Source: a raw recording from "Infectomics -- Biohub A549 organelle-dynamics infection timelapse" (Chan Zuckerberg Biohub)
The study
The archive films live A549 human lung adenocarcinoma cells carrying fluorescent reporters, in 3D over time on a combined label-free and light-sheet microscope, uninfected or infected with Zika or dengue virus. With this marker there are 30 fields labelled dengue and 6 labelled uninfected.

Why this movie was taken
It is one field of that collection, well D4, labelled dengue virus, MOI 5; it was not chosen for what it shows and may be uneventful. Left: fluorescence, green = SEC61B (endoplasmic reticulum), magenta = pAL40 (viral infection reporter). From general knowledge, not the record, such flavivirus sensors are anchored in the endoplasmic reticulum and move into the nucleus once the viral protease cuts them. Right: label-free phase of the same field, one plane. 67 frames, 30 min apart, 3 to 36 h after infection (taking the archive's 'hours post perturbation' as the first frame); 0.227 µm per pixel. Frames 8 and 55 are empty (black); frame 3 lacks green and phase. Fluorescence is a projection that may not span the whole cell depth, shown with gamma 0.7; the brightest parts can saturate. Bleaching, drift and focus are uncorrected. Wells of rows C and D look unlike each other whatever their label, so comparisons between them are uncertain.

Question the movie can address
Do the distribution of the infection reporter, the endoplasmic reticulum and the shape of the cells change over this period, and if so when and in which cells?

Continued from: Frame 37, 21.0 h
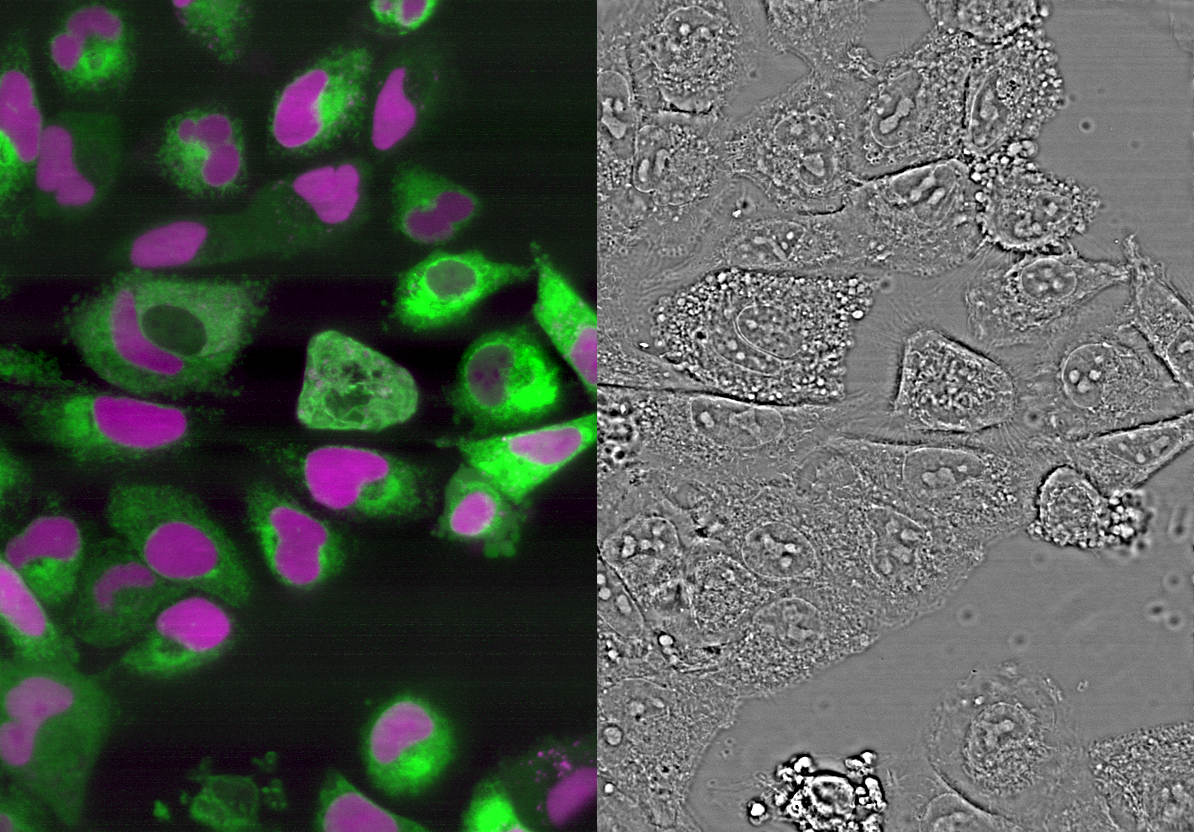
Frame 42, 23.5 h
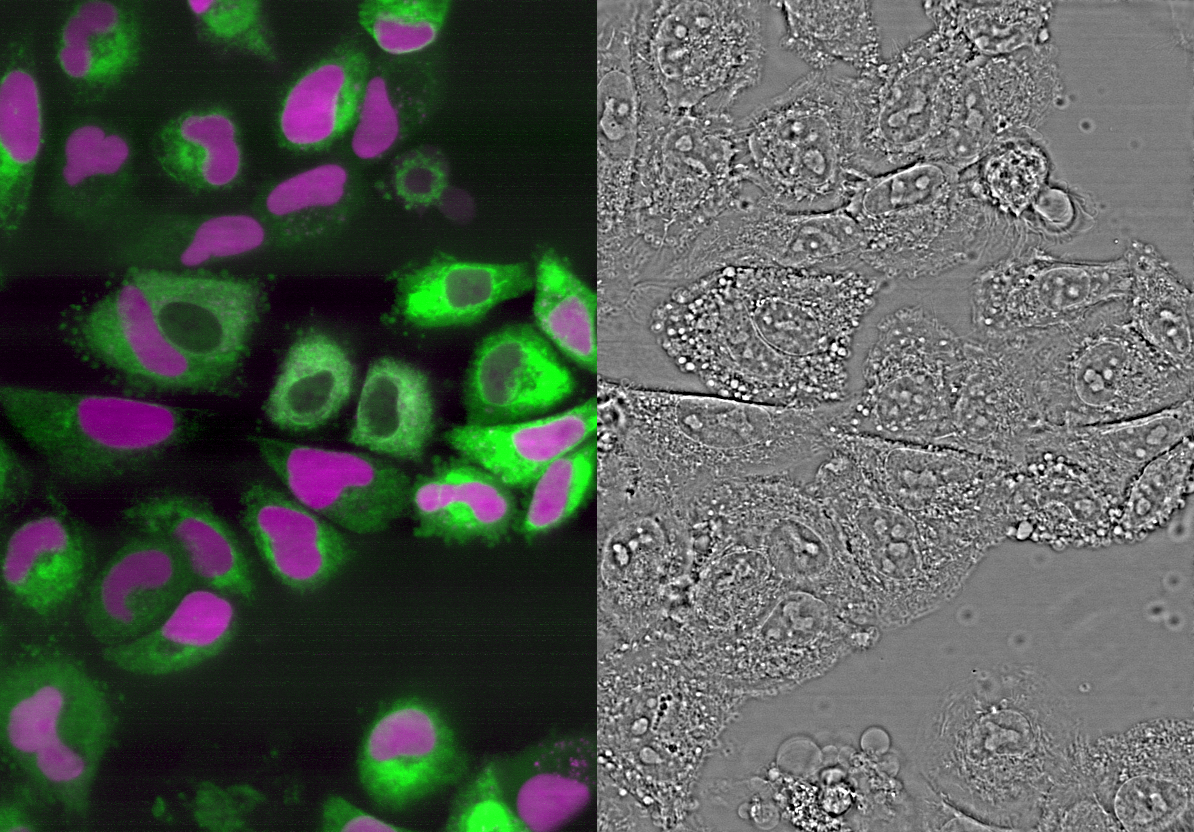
The central-right cell completes division and provides the clearest internal control yet. By 21.5 h it is round with ER encircling a clear centre, by 22.0 h two daughters replace it, and through 23.5 h their rebuilt nuclei stay dark while reporter overlaps SEC61B outside. Mitosis alone therefore does not load these nuclei; without a released pool to inherit, the reporter probably remains membrane-anchored.

The lower-right division now looks complete: the second blebbing body settles as a small round cell by 23.0 h and spreads by 23.5 h with reporter in its nucleus. A neighbour moving in is possible. The attached sister keeps a lobed, almost divided nucleus, perhaps from faulty segregation after the long mitosis.

A responder above the SEC61B-rich group abruptly contracts at 22.0 h. Its nuclear reporter then drains, leaving a dark centre ringed by ER fragments while faint reporter fills a swelling bleb. Death with nuclear leakage is likelier than mitosis, but one case cannot tie it to infection.

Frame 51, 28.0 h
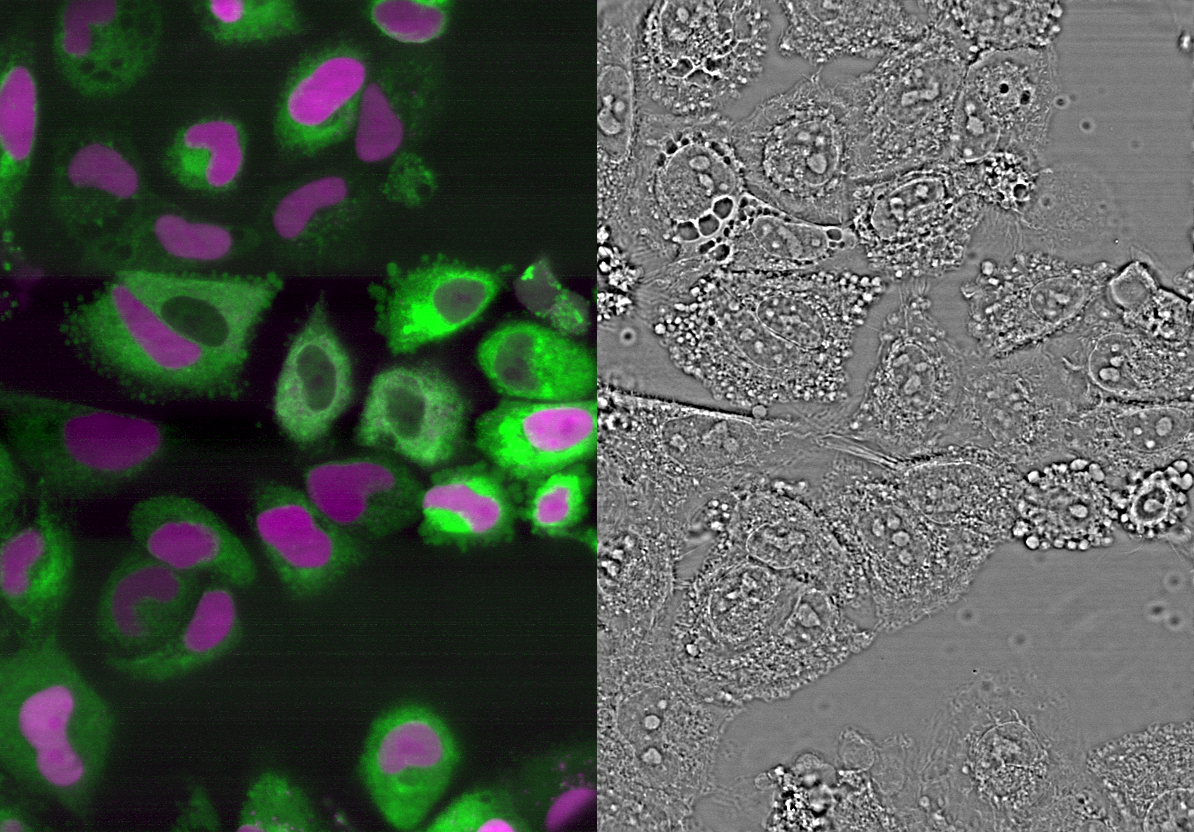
Stress now appears as vacuolation, which spreads among the upper responders without emptying their nuclei. Two upper-left cells fill with large, phase-lucent vacuoles by 26.0 h, and a neighbour joins by 28.0 h. In the topmost cell the cavities are gaps in SEC61B, so swollen endosomes, lysosomes or macropinosomes are possible. Dilated ER, reported for Zika virus (PMC6971992), is not excluded, because SEC61B marks membrane rather than lumen. Another responder's large vacuole bends its nucleus at 26.0–27.0 h and has largely gone by 28.0 h, so some swelling is reversible.

Death also continues. The drained cell loses its bleb's reporter and becomes a blebby remnant, supporting death. A SEC61B-rich right-edge cell collapses into fragments between 24.0 and 25.0 h, while a neighbouring responder below contracts and blebs with reporter still in its nucleus.

The central-right daughters stay nuclear-dark and unvacuolated. Several responders' nuclei dim while others, such as the SEC61B-rich responder at the right edge, brighten, so uniform bleaching is not the explanation; focus, reporter synthesis and loss could each differ between cells.

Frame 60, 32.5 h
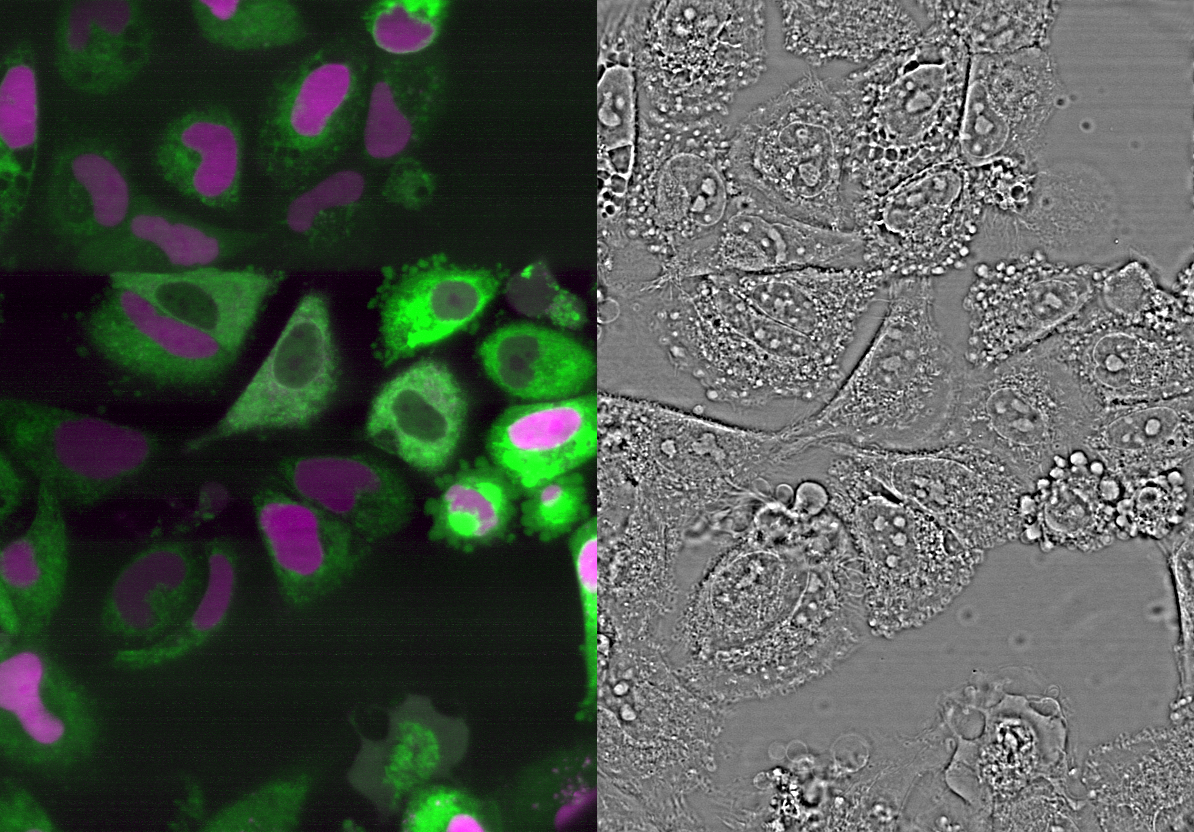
Death of reporter-positive cells now dominates, in two forms. In the left-central cluster, one responder's nucleus shrinks to a faint spot by 29.0 h and only vesicles remain by 29.5 h, which fits rapid apoptosis. The lower cell contracts at 29.5 h and has lost most nuclear reporter by 30.5 h. By 32.0 h it has ballooned into a thin, faintly labelled sheet around clumped ER, suggesting nuclear leakage and membrane failure like the 22 h death. The smaller blebbing SEC61B-rich cell also condenses its nucleus. Earlier nuclear-negative deaths still prevent blaming infection alone.

Nuclear loss is not always fatal. At 31.5 h the upper responder with the kidney-shaped nucleus loses about half its nuclear reporter to a brightened cytoplasm without rounding, and by 32.0 h the nucleus is filled again. A nuclear envelope rupture that reseals would do this.

Vacuolation shifts between cells: the large upper-left cavities resolve by about 31 h, while small ones gather around the upper responder's nucleus. That supports reversible swelling, though their identity is unproven.

The central-right daughters stay nuclear-dark, and one extends a tail. In the two-nucleus pair, a sharper boundary now separates regions with different reporter-to-SEC61B ratios, so I favour two closely apposed cells, only one of them responding.

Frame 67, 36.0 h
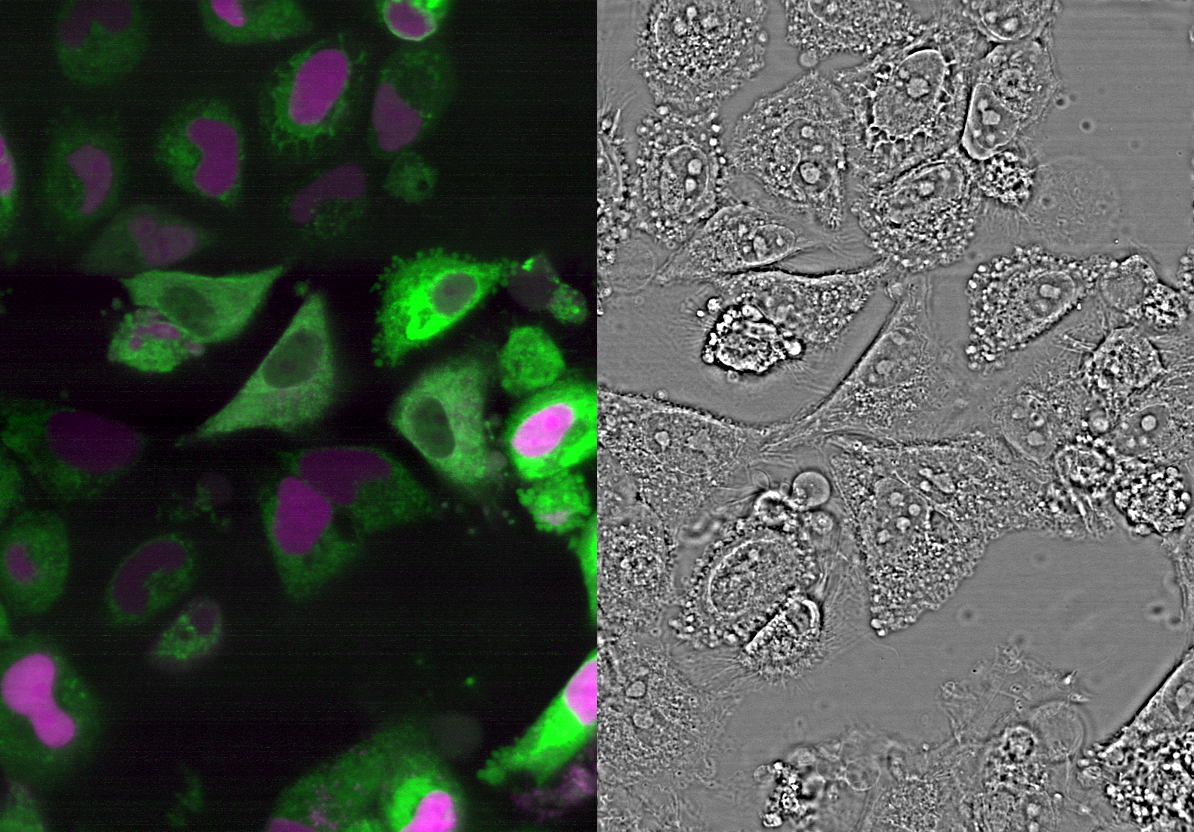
More responders lose nuclear compartmentation and regain it, repeating the 31.5 h event. At 35.0 h reporter drains from the upper responder's nucleus into its cytoplasm, halving the nuclear signal, and by 36.0 h the nucleus is filled again. The bilobed lower-left responder likewise fades and shows diffuse cytoplasmic reporter by 35.5 h, then refills. A third, above the two-nucleus pair, starts leaking at 34.5 h as its nucleus creases and has not recovered by 36.0 h. None divides, so nuclear-envelope rupture, repair and re-import are likely. A transport defect is possible, since the dengue protease can damage nuclear pore proteins (PMC7354628).

Elsewhere loss is probably terminal. The blebbing SEC61B-rich cell loses its nuclear reporter by 33.5 h and crumbles into membrane debris. The narrow-nucleus cell at the lower left, wrapped around a rounder neighbour, shrinks from 35.5 h. The responder in the two-nucleus pair collapses by 36.0 h while its nuclear-dark neighbour stays spread, strongly supporting two separate cells. An SEC61B-rich right-edge cell also rounds and loses its nuclear outline, but mitosis is not excluded.

The central-right daughters remain nuclear-dark and spread. Reporter response and late damage coexist in several cells, but virus-specific killing remains unproven.

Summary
These A549 cells carry a reporter that overlaps the ER at first and should enter the nucleus once dengue protease cuts it. From 3 to 5.5 h it stays with SEC61B and in puncta while cells move and divide. From about 6 h one cell next to a SEC61B-rich neighbour gains nuclear reporter as its ER loses it. Others follow at their own pace: of the nuclei that could be measured, almost none held over 1.5 times the reporter of their ER up to 8.5 h, about half did at 11–12 h, and about 70% from 15 h on. That fits asynchronous infection and resembles the timing of another dengue protease reporter (PMC9640912).

Responders still divide. At mitosis their nuclear reporter spreads through the cell (12.5, 18.0 h), and daughters re-concentrate it quickly, usually within half an hour of separating. The central-right cell never responds, divides at 21–22 h, and its daughters stay nuclear-dark to 36 h.

From about 12 h several responders gather SEC61B into a dense mass beside the nucleus. Blebbing and vacuoles, some reversible, follow, and death becomes frequent after about 28 h. Some cells also died earlier with little or no nuclear reporter.

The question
Largely yes. The reporter changes from about 6 h, in most cells by 15 h, with the central-right lineage and the round nucleus of the apposed pair as dark exceptions; its crescent-shaped partner fills only from about 17 h. The ER changes less sharply: juxtanuclear masses appear in responders, folds at division (21.0 h) and vacuole gaps at 26–28 h. Shape changes throughout through migration and division, while blebbing, shrinkage and fragmentation accumulate late. A second dengue-labelled field in row D makes the same nuclear and ER shift. A third, whose label is doubtful, keeps its nuclei dark and its cells spread and dividing, and the row C uninfected field examined also stays dark in the frames viewed. Neither imaging nor cell cycle alone therefore loads nuclei. There is still no direct viral marker here, and vacuoles also occur in the dark field. Late dimming is uneven, some nuclei losing over half their reporter after 24.5 h while others brighten, so uniform bleaching does not explain it.

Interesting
First, daughters appear to inherit their mother's released reporter: bright responders give bright nuclei, and the nuclear-dark mother gives dark ones. A positive nucleus may therefore record an ancestor's cleavage rather than current protease activity. I am fairly confident. Adding a protease inhibitor before mitosis should leave refilling intact if it is inheritance.

Second, three responders that did not divide lost about half their nuclear reporter and refilled within about an hour (31.5, 35.0 and 35.5 h), and a fourth was leaking at the end. Transient envelope rupture could expose DNA to cytosolic sensors, but a transport defect would look similar. Confidence is moderate. An independent nuclear-import marker plus a cGAS or BAF rupture reporter, filmed every few minutes, would separate them.

Third, the central-right lineage stayed nuclear-dark and spread beside responders, with at most one passing gap in its ER. It may have escaped infection, blocked replication or carried a poorly cleaved reporter. The dark state is clear, its cause unknown. Staining for dsRNA, NS3 and uncleaved reporter at the endpoint, with lineages tracked across fields, would test this.

